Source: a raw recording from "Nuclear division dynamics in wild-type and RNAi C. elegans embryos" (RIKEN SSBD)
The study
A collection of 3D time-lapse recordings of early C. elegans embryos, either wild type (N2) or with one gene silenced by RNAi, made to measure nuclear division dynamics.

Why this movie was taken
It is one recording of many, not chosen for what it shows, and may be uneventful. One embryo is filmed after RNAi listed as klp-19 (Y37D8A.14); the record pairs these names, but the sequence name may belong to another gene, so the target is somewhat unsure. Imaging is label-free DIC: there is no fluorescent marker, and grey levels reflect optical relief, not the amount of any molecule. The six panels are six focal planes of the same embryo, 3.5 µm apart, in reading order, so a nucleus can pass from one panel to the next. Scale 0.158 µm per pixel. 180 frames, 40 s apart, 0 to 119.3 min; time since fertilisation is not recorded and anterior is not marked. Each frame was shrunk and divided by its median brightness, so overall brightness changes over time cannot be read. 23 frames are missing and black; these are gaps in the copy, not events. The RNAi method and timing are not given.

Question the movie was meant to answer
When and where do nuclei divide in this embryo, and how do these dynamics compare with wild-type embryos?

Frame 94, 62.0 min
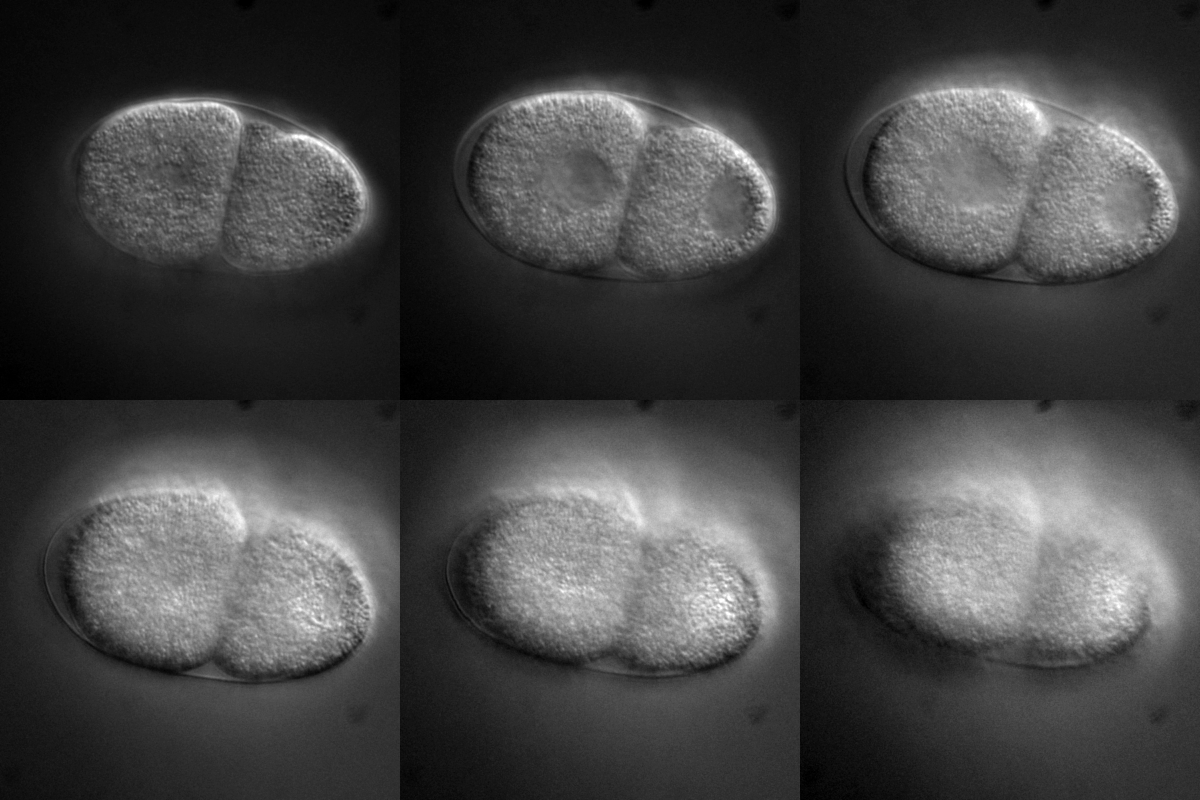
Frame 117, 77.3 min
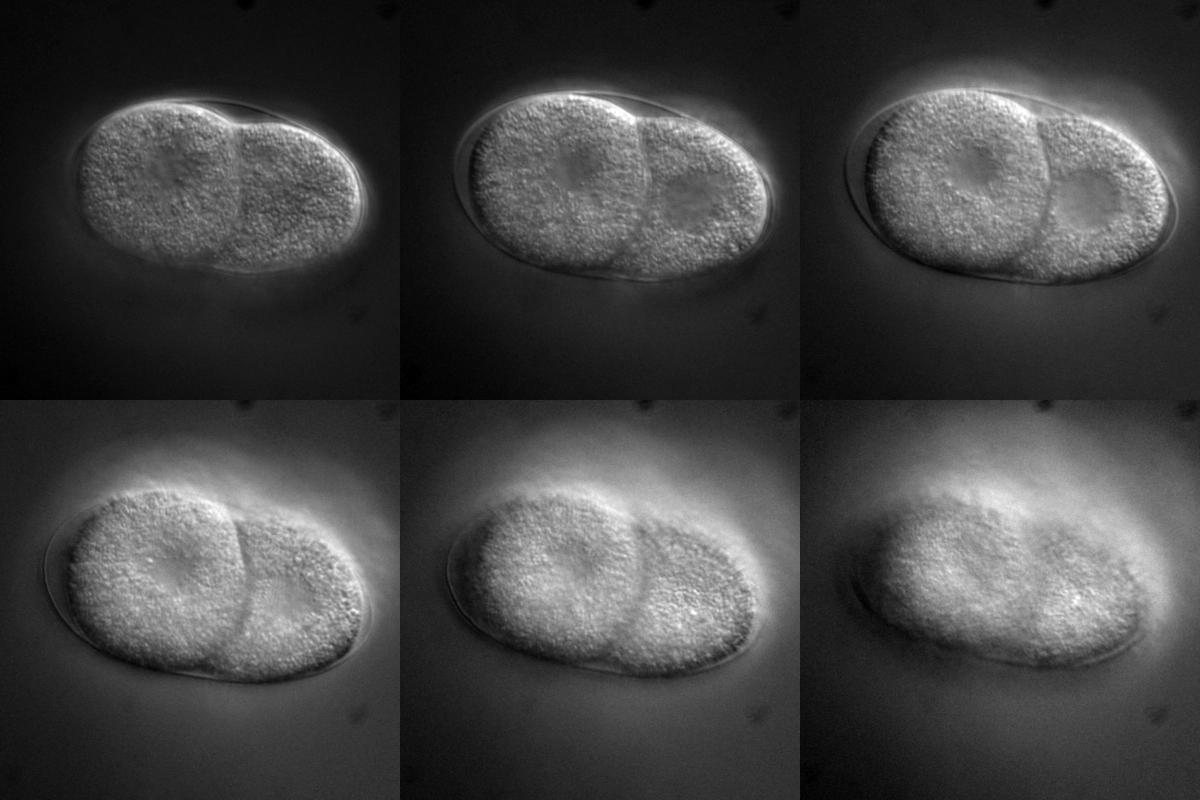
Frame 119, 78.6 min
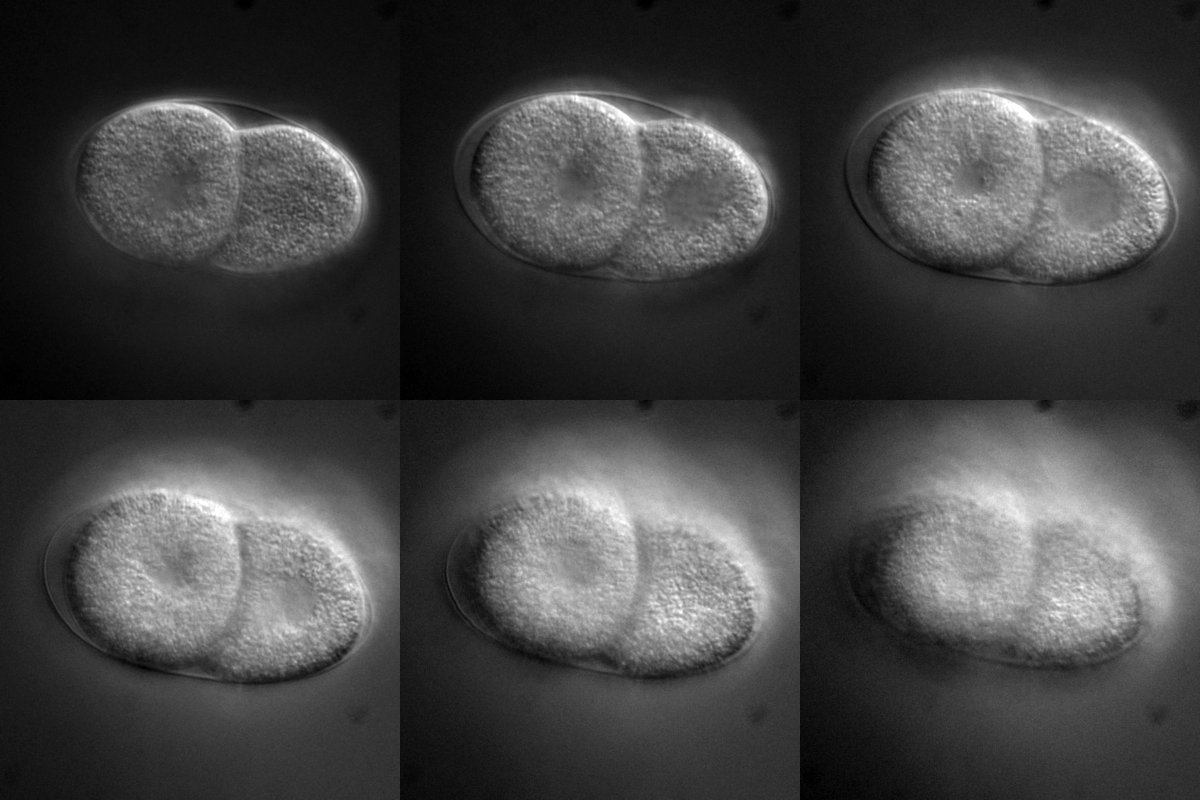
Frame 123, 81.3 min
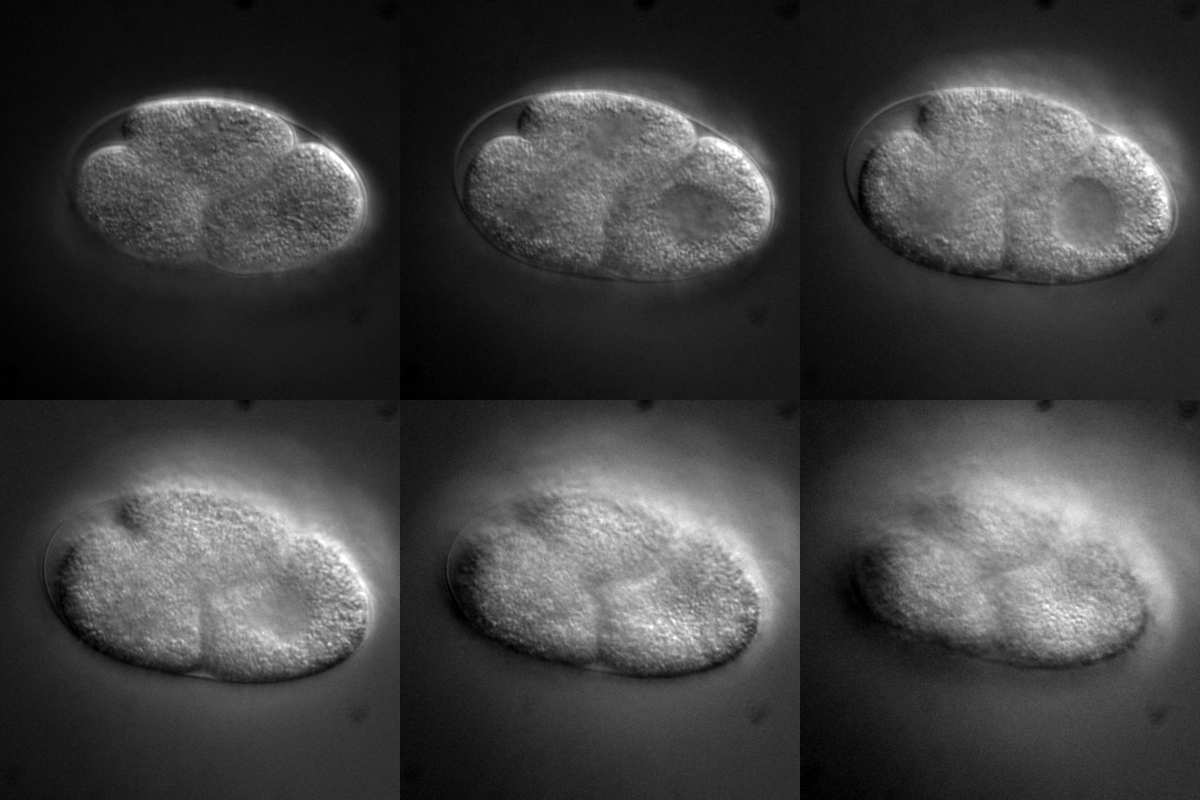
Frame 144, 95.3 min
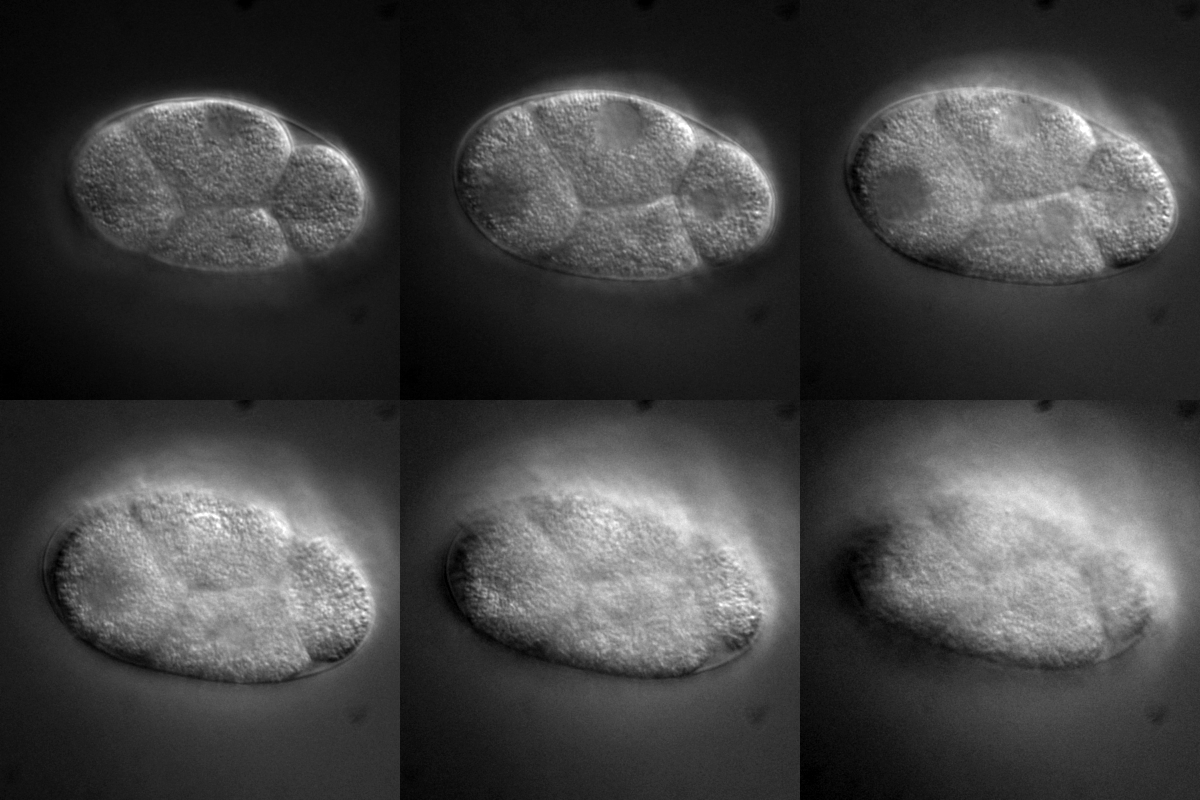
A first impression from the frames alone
AB-P1 division gap is widened more than the overall cycle. AB furrows at 80.0 to 81.3 min, while P1 keeps a large, sharply outlined round nucleus to about 84.6 min and furrows at 89 to 90.6 min. The lag of about 8 to 9 min compares with about 2 to 3 min in wild-type recordings noted earlier, whereas AB's cycle is lengthened only about two and a half times. In other work the replication checkpoint delays P1 more than AB, and the PLK-1 and CDC-25 mitotic activators favour AB. Either could amplify P1's delay; that link is inference.

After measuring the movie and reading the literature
Second cell waits unusually long to divide
In one very slow worm embryo the first two cells divide about 10 minutes apart instead of about 2, more than its general slowing predicts, but the same pattern is already known from embryos with trouble copying their DNA, and the cause here is untested.

What cannot be tested comes first. The claim needs other slow or cooled embryos to set the expected lag, and a checkpoint depletion to test the cause; neither exists here. The only klp-19 replicate came out against a gene effect: it is 1.26-fold slow and its lag, 2.0 min, is ordinary. The finding rests on one embryo.

In 4 of 4 wild-type recordings P1 divides 2.0 to 2.3 min after AB. In this embryo AB's furrow appears between frames 119 and 121 and P1's between 134 and 136, a lag of nearly ten minutes. That observation is confirmed.

All cycles here are slow. AB's furrow-to-furrow cycle is 2.5 times wild type, P1's 2.8, the lag 4.4. Lag over AB cycle is 0.29 against 0.13 to 0.19. With one frame of error on every event it is 1.3 to 2.3 times the wild-type mean, and exceeds all four with probability 0.95; timed by nuclear envelope breakdown, 0.89. The lag is a small difference between long cycles: P1 interphase stretches only about 10% more than AB's, an excess of about 4 min. Variation among slow embryos is unknown.

Most of the lag, 7.7 min, is present by nuclear envelope breakdown, so P1 enters mitosis late; its mitosis is then also slow, 5.0 min against 2.4. AB's daughters stretch about 2.8-fold, slightly more than AB. Some late slowing may therefore contribute, but too little to stretch the lag fivefold.

Raw frames were scored plane by plane, without projection or averaging. Brightness normalisation does not move events in time. Four frames near the events are black, and gaps and 40-s sampling leave about one frame of doubt per event, far less than the lag. Scoring was unblinded.

The nearest paper I opened reports this pattern: under hydroxyurea or UV-C, P0 is delayed most, P1 next, AB least, with UV-C indices giving P1/AB of 1.10, the value seen here. The normal lag is attributed to checkpoint activity in P1 and to PLK-1 and cyclin B3 in AB. That any of these amplifies the lag here is inference, and the slow mitoses of P0, AB and P1 speak against replication stress alone. The slower of the other embryos do not have larger ratios, so a proportional line is not established either.

The record has no analysis and no source paper was found. I judge it a real but ordinary case: one slow embryo, cause unknown, consistent with the known greater sensitivity of P1.

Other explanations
(1) Uniform slowing (cold, hypoxia, compression, poor health) plus embryo variation. For: every phase is slow, and the mild replicate suggests embryo condition rather than gene; only one slow embryo, and NEBD exceeds all WT with probability only 0.89. Against: ratio 0.29 lies outside 4 of 4 WT, and the slower embryos of the rest (WT 071220, 0.13; replicate, 0.12) have lower, not higher, ratios. That also means a proportional line is itself not established by these six embryos. About 25%.
(2) Rate drifting in time. For: ABa/ABp (AB furrow to NEBD about 52 frames against 18.5 in two WT) stretch about 2.8x, slightly more than AB's 2.66x, so some late slowing may contribute; P1 mitosis stretches more (2.1x) than AB's (1.7x). Against: the NEBD lag is stretched about 5x. About 15%.
(3) Weak mitotic activators (PLK-1, cyclin B3, CDC-25) magnifying their AB bias. Fits slow mitoses and late entry; not separable from the checkpoint by DIC. About 20%, within the 55% above.
(4) Scoring or gap artefact: frames 118, 120, 122, 132 are black but adjoining frames bound both furrows. Under 5%.

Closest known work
Nearest, opened: PMC5058509, replication stress in early embryos, 2016. Same: DIC timing from cortical ingression to NEB; P1 delayed more than AB, P0 most; P lineage always highest. Differs: HU or UV-C on N2, ten embryos per point; slow mitosis not described in the passages read. What is left as new: only that one embryo recorded after klp-19 RNAi shows the pattern together with slow mitosis.
Opened in passages: PMC7859328, PLK-1 review, 2021: P1 divides about 2 min after AB; attributes it to ATL-1/CHK-1 in P1 and PLK-1 and cyclin B3 in AB. Differs: no slow embryo.
Cited there, not opened: Brauchle 2003, Encalada 2000 (div-1), Budirahardja 2008, Rivers 2008; Benkemoun 2014 (PMC4033775, not available).
Search openings only: PMC10634869 (KLP-19 in anaphase; opening has no AB-P1 timing); PMC4309120 (cycle duration and volume).

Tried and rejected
Outline solidity as automatic furrow detector: unreliable. Smooth-area tracking after NEBD: spindles mimic nuclei; used only as support for NEBD. Four-cell test of P1's daughters: EMS and P2 are in interphase at frame 180, while proportional EMS NEBD would fall near frame 187; movie too short. Missing frames as the cause: rejected by adjoining frames. WT 071220 P1 furrow lies near black frame 43 (scored 42.75). AB/P1 volume ratio was not measured, so a size contribution is untested.

